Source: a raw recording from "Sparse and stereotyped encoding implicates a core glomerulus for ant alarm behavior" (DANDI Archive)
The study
The authors image the antennal lobe, the first smell centre of the brain, in living clonal raider ants (Ooceraea biroi) given alarm pheromones, general odorants or paraffin oil (negative control). They ask how alarm pheromones are represented across glomeruli and how alike this is between individuals.

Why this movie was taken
It is one of many odour trials and was not chosen for what it shows; it may be uneventful. A worker 97-104 days into adulthood (ObirOrco-QF2, 15xQUAS-GCaMP6s, ie1-DsRed) received 3% 6-methyl-5-hepten-2-one from 2.3 to 7.3 s. GCaMP6s in olfactory sensory neuron axons brightens as calcium rises. Right antennal lobe; up is lateral, right is anterior, though the picture may be rotated or mirrored. Left: fluorescence, dim planes brightened. Right: rise over the first two volumes, black 0% or less to white +185%; falls are not shown. Two-photon maximum projection of 8 of 33 planes, 35-140 µm deep, so depths overlap. 40 volumes, about 1.2 s apart, 0-47.18 s; 0.385 µm per pixel. Sideways shifts were cancelled; drift in depth and bleaching were not, and movement can cause speckle, patches or bright edges.

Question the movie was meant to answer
Does calcium in the lobe change around this odour, and if so where, when and for how long?

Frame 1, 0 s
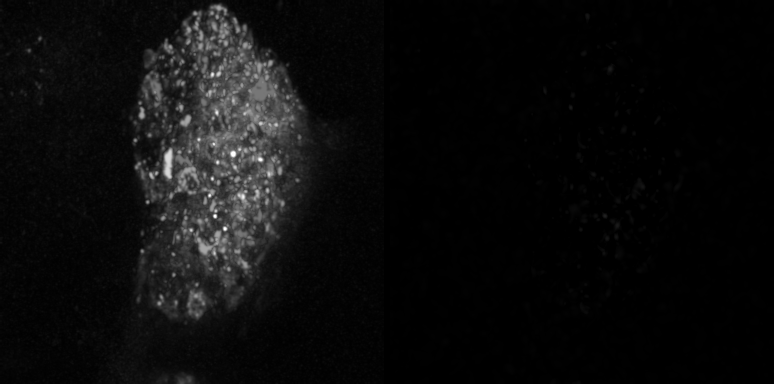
The olfactory sensory neurons of this clonal raider ant send their axons from the antenna into the antennal lobe, where they end in glomeruli. In insects, each glomerulus generally gathers axons from neurons expressing the same odorant receptor, all of which work with the co-receptor Orco; ants have several hundred glomeruli. When odorant opens these receptor channels, the neurons fire, calcium enters their terminals, and transmitter reaches projection neurons and local interneurons. GCaMP6s, driven here through Orco, reports only that sensory input, not the lobe's output. The experiment asks which glomeruli 6-methyl-5-hepten-2-one recruits, a ketone that serves several ant species as an alarm pheromone.

The odour is still 2.3 s away, so the axons are at rest. Their resting GCaMP6s fluorescence fills an elongated lobe with a sharp edge, densely packed with glomerulus-like patches, ring-like profiles and bright puncta. The puncta could be axon swellings or autofluorescent material, and projected depths overlap, so single glomeruli cannot be assigned. The rise map holds only faint, scattered specks, with no glomerulus-sized patch standing out. Because this volume is half of its own baseline, that near-blankness is partly built in; the specks are probably noise or slight movement, and spontaneous activity cannot be judged yet.

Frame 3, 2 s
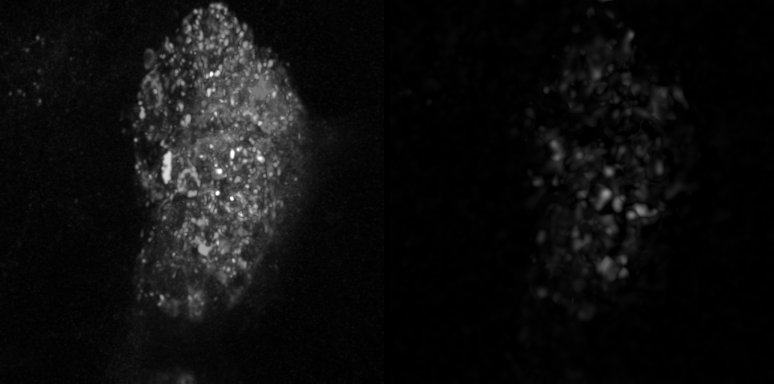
The odour has only just switched on, and the sensory axons may be starting to respond, but tissue movement probably explains much of this change. After two nearly blank volumes, the rise map abruptly fills with rounded patches across most of the lobe, strongest in its central and medial parts. Ketone-activated receptors would depolarise the axons and let calcium into their terminals, and GCaMP6s could begin to report this within one volume.

However, the resting anatomy changed in the same step. Bright puncta shifted or stretched, and the ring-like profile near the medial end lost definition, as if different depths had come into view. Dark gaps and curved edges between patches fit such a displacement, perhaps from the ant reacting to the odour or its onset. This is also the first volume outside the baseline, so the earlier built-in suppression is gone. Patches that persist once the anatomy settles would make better candidates for recruited glomeruli.

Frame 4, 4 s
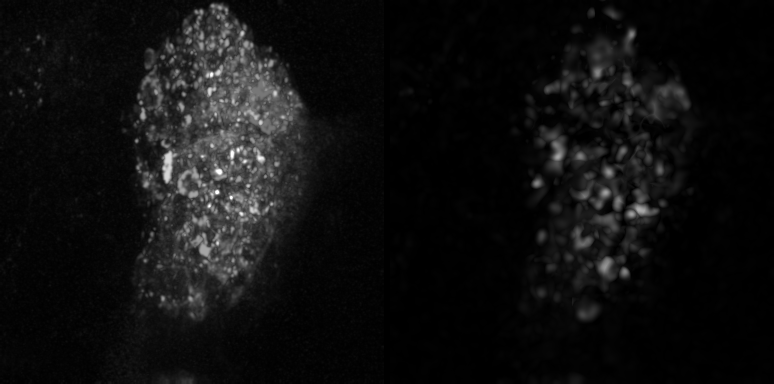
With the ketone now flowing over the antenna, some sensory axons may be building up calcium, but a continuing shift in depth still explains much of this pattern. The patches from the last note mostly persist in the same places and strengthen. The paired patch in the anterior central-medial lobe stays bright, the posterior-edge patches intensify, and a broad patch at the anterolateral margin fills in. Sustained receptor firing would keep calcium entering the terminals, and slow GCaMP6s would accumulate signal over successive volumes, so this step-by-step growth fits a response.

Yet the lobe has not settled. Its medial part looks dimmer and less sharply bounded, the elongated bright body near the posterior edge has narrowed, and one large central patch has broken into smaller pieces. Progressive tissue displacement would also make fixed patches grow. Their spread across nearly the whole lobe also argues for movement, since an odour usually recruits only a subset of glomeruli. Decay after odour offset would help separate the two.

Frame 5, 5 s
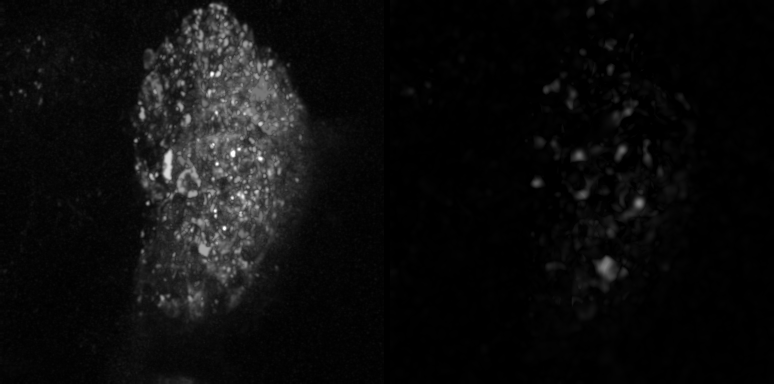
The sensory axons have lost most of their apparent rise in a single volume, although the ketone should still be flowing until 7.3 s. Receptor adaptation or inhibition of the terminals by local interneurons could cut calcium entry. Even so, GCaMP6s releases calcium slowly, so such an abrupt, nearly lobe-wide fall more likely means that displaced tissue moved back toward its baseline depth. Bright puncta rearrange in the same step, which supports this. The broad anterolateral patch and strongest posterior patch nearly vanish, so their growth at 4 s now looks largely like movement.

A sparser set of compact patches remains: a strong medial one, a small posterior-edge one, and two in the central lobe, all where they were at 4 s. These are better candidates for recruited glomeruli, though residual displacement is still possible. The anterior central-medial pair is less secure, because its elongated part is gone and the surviving round spot sits slightly displaced.

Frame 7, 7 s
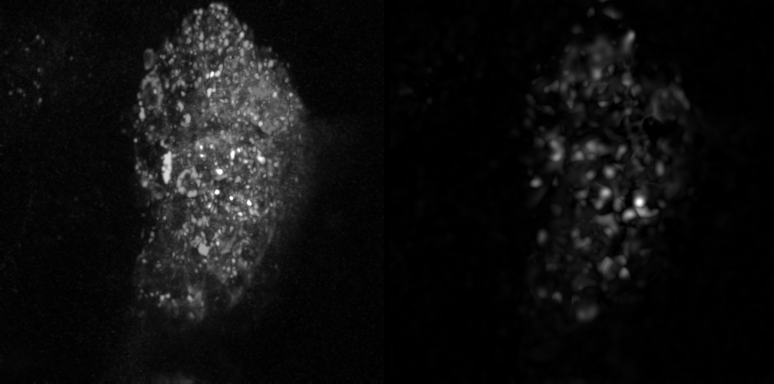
One spot in the anterior central-medial lobe now stands out, and it could report odour-driven calcium in a few sensory axons, although a moving bright punctum is at least as likely. Around 6 s the lobe briefly returned toward its baseline depth, as the ring-like profile at its medial end reappeared, and most of the apparent rise vanished. The round spot nevertheless brightened in place, and it is the strongest signal at 7 s. Two central patches were also visible at 6 s and persist: one had already appeared at 2-4 s and dimmed at 5 s, while the other is newer. Sustained receptor firing would load GCaMP6s progressively in the way the round spot grew.

By 7 s, near odour offset, patches and dark gaps again fill the lobe while the medial ring fades, so displacement has probably returned. The posterior-edge patch vanished and came back in place with these shifts, which suggests movement. The round spot, less secure at 5 s, is now the best of several weak candidates, while the posterior-edge and strong medial patches fit movement better.

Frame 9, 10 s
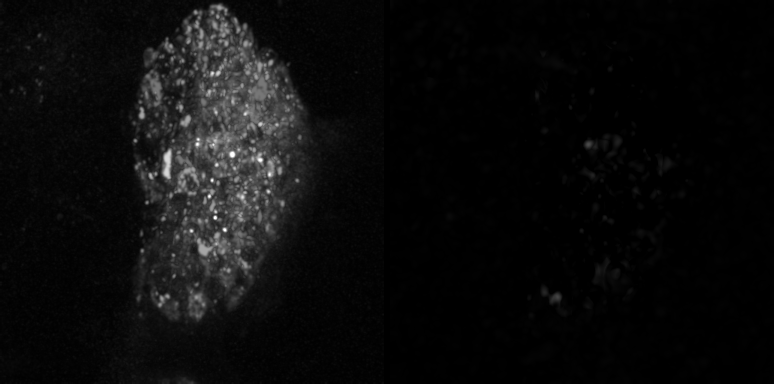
The sensory axons now show almost no rise above baseline, about two seconds after the ketone was switched off, and the collapse was too sudden to be mainly calcium clearance. At 8 s the patches stayed as widespread and several grew, including the posterior-edge one, and a faint ring-shaped rise appeared in the anterior central lobe. One volume later nearly all vanished together, just as the medial glomerulus-like profiles and ring reappeared. The lobe therefore probably moved back toward its baseline depth.

The round spot dimmed only slightly by 8 s, then disappeared with everything else, so a displaced bright punctum explains it at least as well as odour-driven calcium. A faint central cluster and a small medial pair remain, which could be slight misalignment.

This well-matched view shows no strong response yet, but it may come too early to exclude one. In a later study with the same kind of imaging, responses were typically not detected in the first five volumes and the peak was taken from the ninth to fourteenth (PMC11265976). In another trial of this ant, with 4-methyl-3-heptanol, responding glomeruli began to brighten only at about 7-9 s.

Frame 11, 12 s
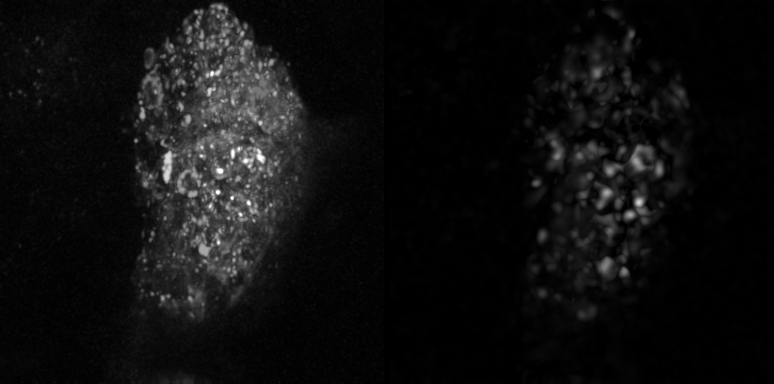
Sensory axons in one anterior central glomerulus are probably now loading with calcium, while the lobe as a whole has moved again. At 11 s the anatomy still nearly matched baseline and only a few small central spots stood out, yet bright puncta in the anterior central lobe had begun to brighten. By 12 s they form a bright cluster with a strong ring-shaped rise, clearly brighter than at 7 s, when the lobe lay in nearly the same position. Patches also fill most of the lobe in this step as the medial glomerulus-like profiles fade, which again fits displacement.

A start about four seconds after the nominal odour offset still allows an odour response, because in this preparation responses usually peak around the ninth to fourteenth volumes (PMC11265976). In another ant given the same ketone, a ring-shaped glomerulus in the anterior central lobe began to brighten at about 8-10 s. Drift in depth could contribute here.

Two compact central spots also began at 11 s and strengthen in place. One is the round spot of 5-8 s, and its return with the displacement keeps a displaced punctum likely.

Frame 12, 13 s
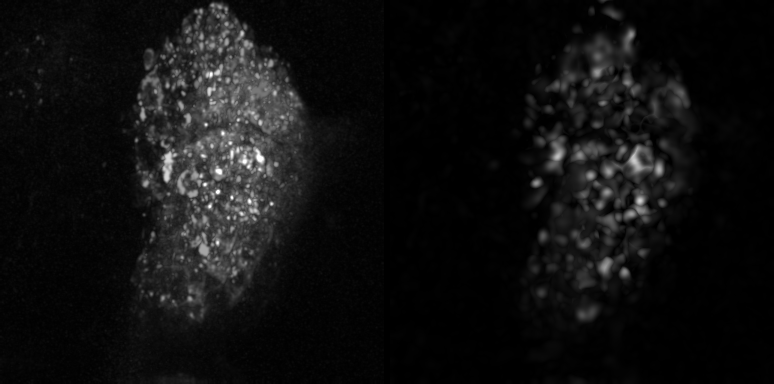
The lobe is probably still moving away from its baseline depth, so most of the stronger, wider rise gives little evidence of new calcium entry into the sensory axons. The posterior-edge patches brighten, and signal spreads along the anterolateral margin and lateral tip. In the same step the elongated bright body near the posterior edge breaks up, the ring-like profile beside it opens into a C, and one central patch splits in two. Much of this repeats 2-4 s, which further favours a recurring displacement as the main source of the early pattern, although two episodes cannot establish a rhythm.

The anterior central glomerulus is the exception. Its ring-shaped rise stays in place with sharper edges, and its puncta are clearly brighter than at 8 s, when the lobe was displaced to a similar position. Calcium in its axons therefore explains it better than displacement alone. The compact central spots hold in place with little growth, so they remain unresolved.

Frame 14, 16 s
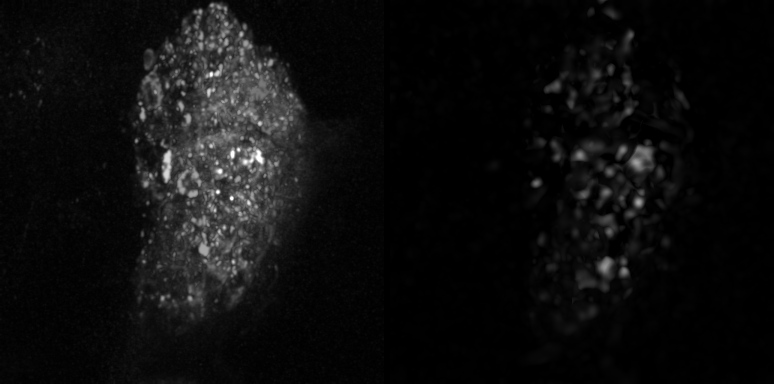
The lobe probably held its displaced position until about 15 s, then moved partly back toward baseline depth. The widespread rise grew slightly, then fell across most of the lobe within one volume. The anterolateral margin, lateral tip and posterior-edge patches dimmed most, just as the elongated bright body became solid again and the C-shaped profile beside it closed into a ring. So sudden and broad a loss does not fit slow calcium clearance from GCaMP6s in the sensory axons.

The return is incomplete, since the medial ring has not clearly reappeared and compact patches remain in the medial and central lobe and at the posterior edge, broadly like the sparse set left at 5 s.

The anterior central glomerulus does not follow the fall. Its dark centre has filled in, as expected if a different depth of it is in view, but its axons stay as bright as before and far brighter than when the lobe eased back at 5-6 s. Displacement alone would have dimmed them with the rest, so a lasting calcium rise in this glomerulus is now likely.

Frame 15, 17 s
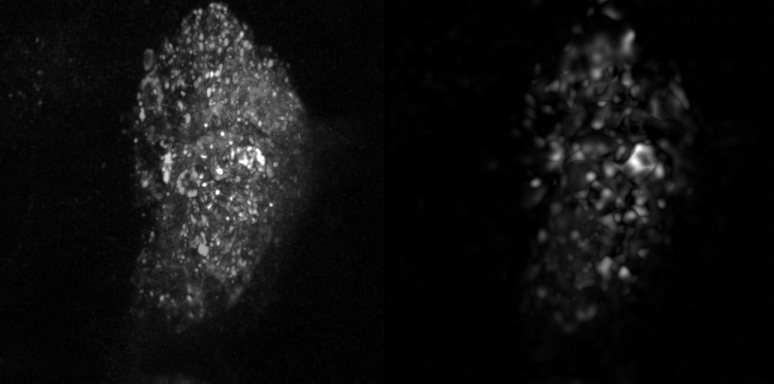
The lobe has probably been displaced again, ending the partial return at 16 s. The rise in the sensory axons spreads again about ten seconds after odour offset, reaching the lateral tip, anterolateral margin and posterior edge. In the same step the elongated bright body near the posterior edge breaks up, as it did at 13 s.

The anterior central patch regains its dark centre as the bright puncta there rearrange into a ring. In honeybees, sensory axons mainly fill a glomerulus's outer rim, so a ring could be a slice through its middle and a filled patch its cap. If ants are similar, these switches fit one glomerulus shifting in depth, though the bright puncta may instead dominate the pattern.

Neighbouring central spots behave differently: one dims and loses its outline, another appears abruptly, and others persist. This does not resemble shared calcium decay, but independent spontaneous activity in a few axons cannot be excluded.

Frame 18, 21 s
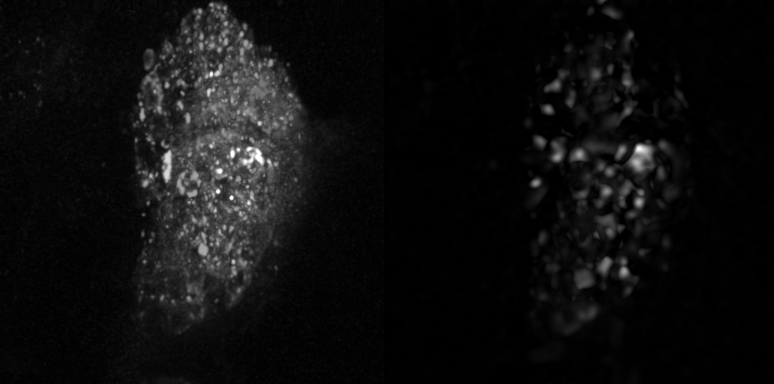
The antennal lobe probably stayed displaced until about 19 s, then moved partly back toward baseline depth. The rise in the sensory axons grew slightly over three volumes, then fell across much of the lobe in one step, most clearly at the lateral tip and anterolateral margin. As at 16 s, the elongated bright body near the posterior edge became solid again, and the anterior central patch's dark centre partly filled. A compact central spot vanished in the same step, so its calcium need not have changed.

Widespread rises have now begun near 2, 7, 12 and 17 s. That spacing of about five seconds strengthens the case for recurring movement, perhaps from haemolymph pumping or muscle contraction, though sampling every 1.2 s could disguise a faster rhythm. The first rise's match with odour onset may therefore be coincidence. The posterior-edge patches that remain may reflect incomplete return, but the anterior central glomerulus keeps its full brightness through this second return, which fits persistent calcium in its axons better.

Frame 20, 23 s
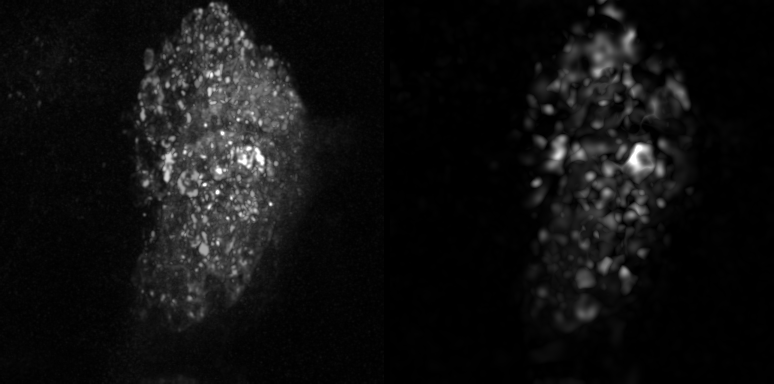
The antennal lobe probably moved further back toward baseline depth by 22 s, then was displaced again within one volume. At 22 s most posterior-edge patches left at 21 s faded while the elongated bright body beside them stayed solid, so incomplete return explains them better than persistent calcium. By 23 s that body fragments and the rise in the sensory axons spreads over the lateral tip, anterolateral margin and posterior edge, almost 16 s after odour offset. This fifth onset came about six seconds after the fourth, so the recurrence is only roughly regular at this sampling.

The anterior central glomerulus behaves differently. It was equally bright at 22 and 23 s, in both positions of the lobe, although it showed no rise in the well-matched view at 10 s. Its clearer dark centre at 23 s fits a depth change, but its brightness does not follow the movement. A sustained calcium rise that began around 11-12 s explains this best, although slow depth drift could add to it.

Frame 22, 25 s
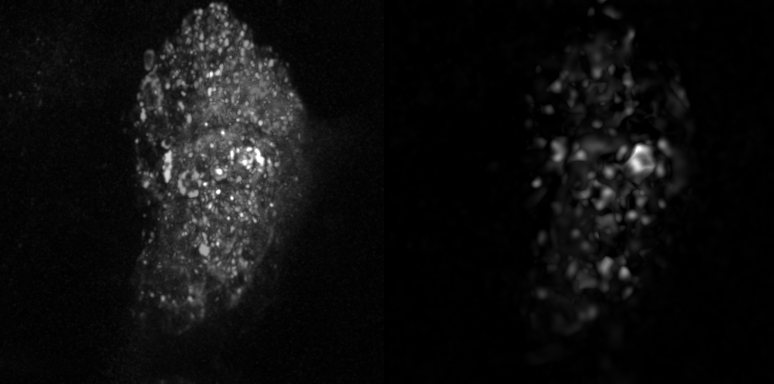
The antennal lobe probably held its displaced position through 24 s, then moved partly back toward baseline depth. The rise in the sensory axons barely changed for one volume, then fell together at the lateral tip, anterolateral margin and posterior edge, while the elongated bright body became solid again. Slow calcium clearance from GCaMP6s would not explain that anatomical change. This is the third such partial return since the odour ended, after those at 16 and 21 s, and this time the displaced pattern lasted about two volumes rather than three.

The fall is uneven. Some central spots dim, but one small cluster brightens and partly merges, as expected if neighbouring glomeruli pass through the imaged depths differently; brief spontaneous calcium there cannot be excluded. The anterior central glomerulus remains the strongest and hardly dims, with its dark centre only partly filled. Its persistence across three returns favours lasting calcium in its axons, with slow depth drift as a smaller contributor.

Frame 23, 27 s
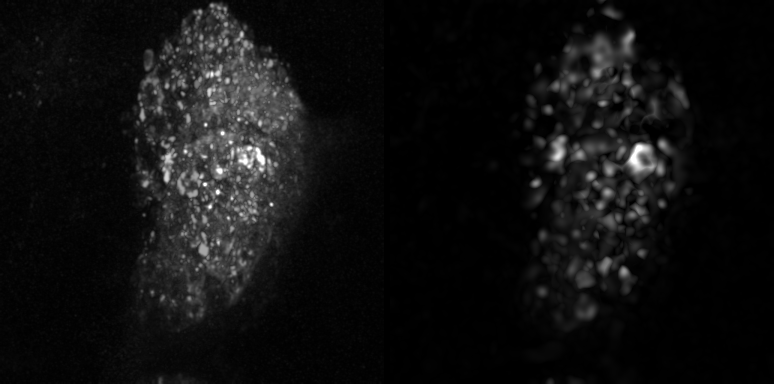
The antennal lobe has probably been displaced again after only one volume nearer baseline, now about 19 s after the ketone stopped. The rise in the sensory axons returns at the lateral tip, anterolateral margin and posterior edge, while the elongated bright body fragments, as in earlier displacements. Ketone-driven receptor firing is unlikely to restart so late, and calcium alone would not break up that body.

This sixth onset follows the fifth by about four seconds, after a gap of about six. Such uneven spacing weakens the case for one steady pump-like rhythm, though coarse sampling could add much of the variation; irregular muscle activity is another possibility.

The anterior central patch again opens its dark centre, as expected if one ring-shaped structure shifts in depth. The small central cluster that brightened and partly merged at 25 s now separates into distinct spots, so changing depth probably explains it better than lasting calcium, although brief spontaneous activity remains possible.

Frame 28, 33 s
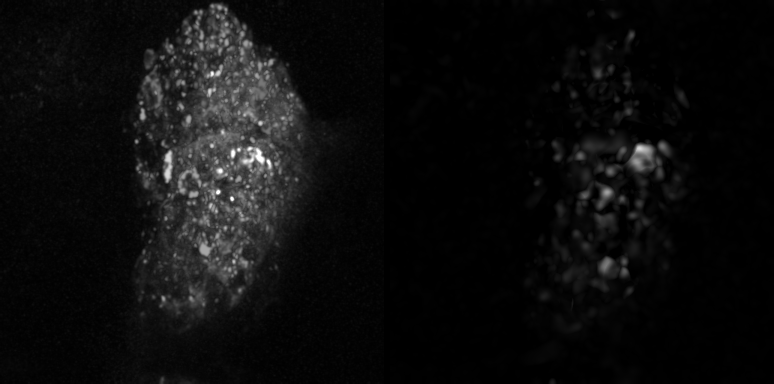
The antennal lobe probably held its displaced position until about 31 s, then moved partly back toward baseline depth within one volume. The rise in the sensory axons changed little for five volumes, then collapsed at the lateral tip, anterolateral margin and posterior edge, as the elongated bright body became solid and the ring-like profile beside it closed. Neither the plateau nor the sudden loss resembles decaying calcium.

This hold outlasted the earlier two- or three-volume ones, so a steady pump-like rhythm now looks unlikely. Repeated switching between similar patterns suggests that the lobe alternates between two preferred positions, perhaps held by irregular muscle contraction.

Separate central spots again give way to a merged cluster, as at 25 s, and a medial patch appears between two that faded; both fit changing depth. The anterior central patch's rise dims and its dark centre partly fills, but its puncta lose little brightness. Movement therefore changes which part of this glomerulus is seen, while calcium in its axons probably stays high.

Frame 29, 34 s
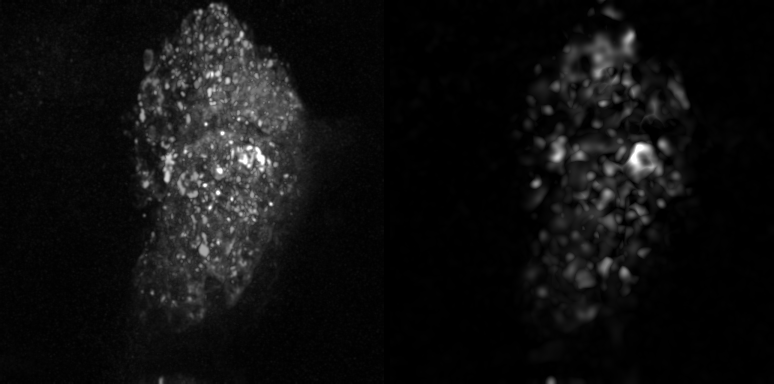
The antennal lobe has probably been displaced again after only one volume nearer baseline, about 27 s after the ketone stopped. The rise in the sensory axons returns at the lateral tip, anterior margin and posterior edge, while the elongated bright body fragments and the ring-like profile beside it loses its closed outline. This seventh onset follows the sixth by about seven seconds, after gaps of roughly four to six, so it fits irregular switching between two positions better than a steady pump.

The anterior central patch reopens its dark centre, while the merged central cluster gives way to narrower spots and the medial patch seen at 33 s shrinks. These reversals within one volume favour changing depth.

A small ring of puncta near the anterior margin, however, brightens for the first time. It was absent when the lobe lay in almost the same position at 27 s, so displacement explains it poorly. The same place responded to 4-methyl-3-heptanol in another trial of this ant, so it is probably a glomerulus whose axons have become active, perhaps spontaneously.

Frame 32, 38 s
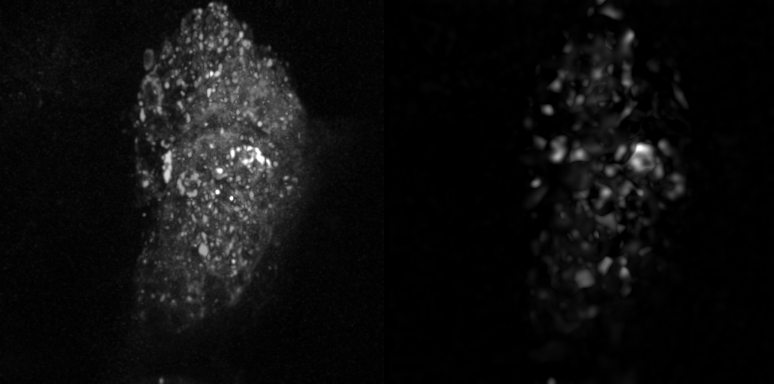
The antennal lobe probably held its displaced position for about three volumes, moving slightly further by 36 s, then went partly back toward baseline depth, about 30 s after the ketone stopped. The rise in the sensory axons fell in one step at the lateral tip and anterolateral margin, and across many central spots. The elongated bright body became solid again and the anterior central patch's dark centre partly filled, as in earlier returns, while its puncta stayed bright. The broad band between the posterior-edge and anterior central patches dims with the rest, so it fits displacement.

The small ring near the anterior margin behaves differently. It has kept its raw brightness since 34 s, through both positions of the lobe, and stands out more clearly now as the widespread rise drops around it. A glomerulus visible only at an intermediate depth would have appeared in the earlier partial returns from 21 to 33 s, and it did not. Late calcium in its axons, probably spontaneous, is therefore the better explanation.

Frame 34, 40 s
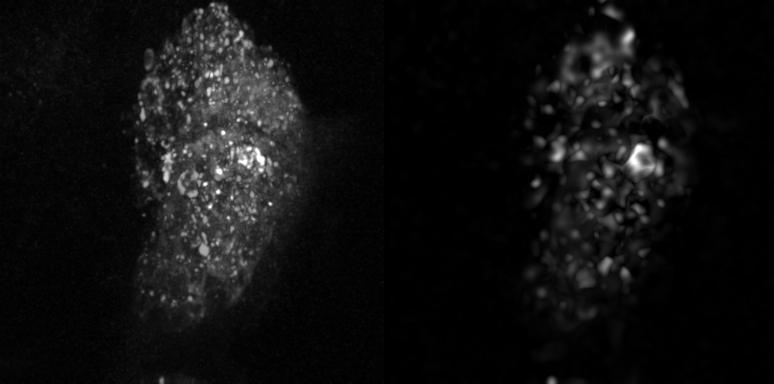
The antennal lobe probably stayed nearer its baseline depth through 39 s, then was displaced again within one volume, almost 33 s after the ketone stopped. The rise in the sensory axons hardly changed at first, then spread over the lateral tip and anterolateral margin as the elongated bright body fragmented. This eighth onset follows the seventh by about six seconds, within the uneven range already seen. Unlike in most earlier displacements, the posterior-edge patches barely strengthen, so the lobe may not return to exactly the same position each time.

The anterior central patch's dark centre widens, while the central cluster again breaks into separate spots. The small ring near the anterior margin persisted at 39 s and now blurs into a diffuse, weaker rise. Its raw fluorescence falls only a little, so displacement probably blurs its outline while the late calcium in its axons declines slowly at most.

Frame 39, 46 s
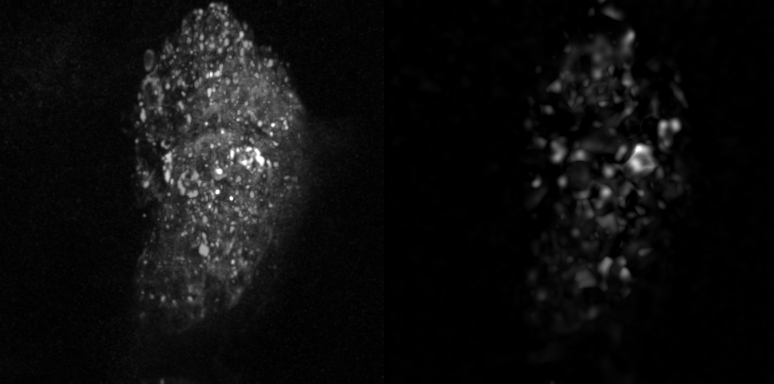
The antennal lobe probably stayed displaced through 45 s, easing back briefly at 42 s, then moved partly back toward baseline depth about 39 s after the ketone stopped. At 46 s the rise in the sensory axons falls at the lateral tip and across many central spots, the elongated bright body becomes more solid, and the anterior central patch's dark centre partly fills, as in earlier returns.

A compact cluster near the anterior margin does not follow this pattern. It appears within one volume at 42 s, keeps brightening while the widespread rise strengthens and then drops, and stands out as two bright lobes at 46 s. It lies about 20 µm lateral to the small ring described earlier, so it is a different structure.

In another trial of this ant, with 4-methyl-3-heptanol, a cluster of the same shape brightened at the same place at about 28-29 s, also long after the odour. The same axons probably fire in late bouts, more likely spontaneously than because of either odour, although local drift cannot be excluded.

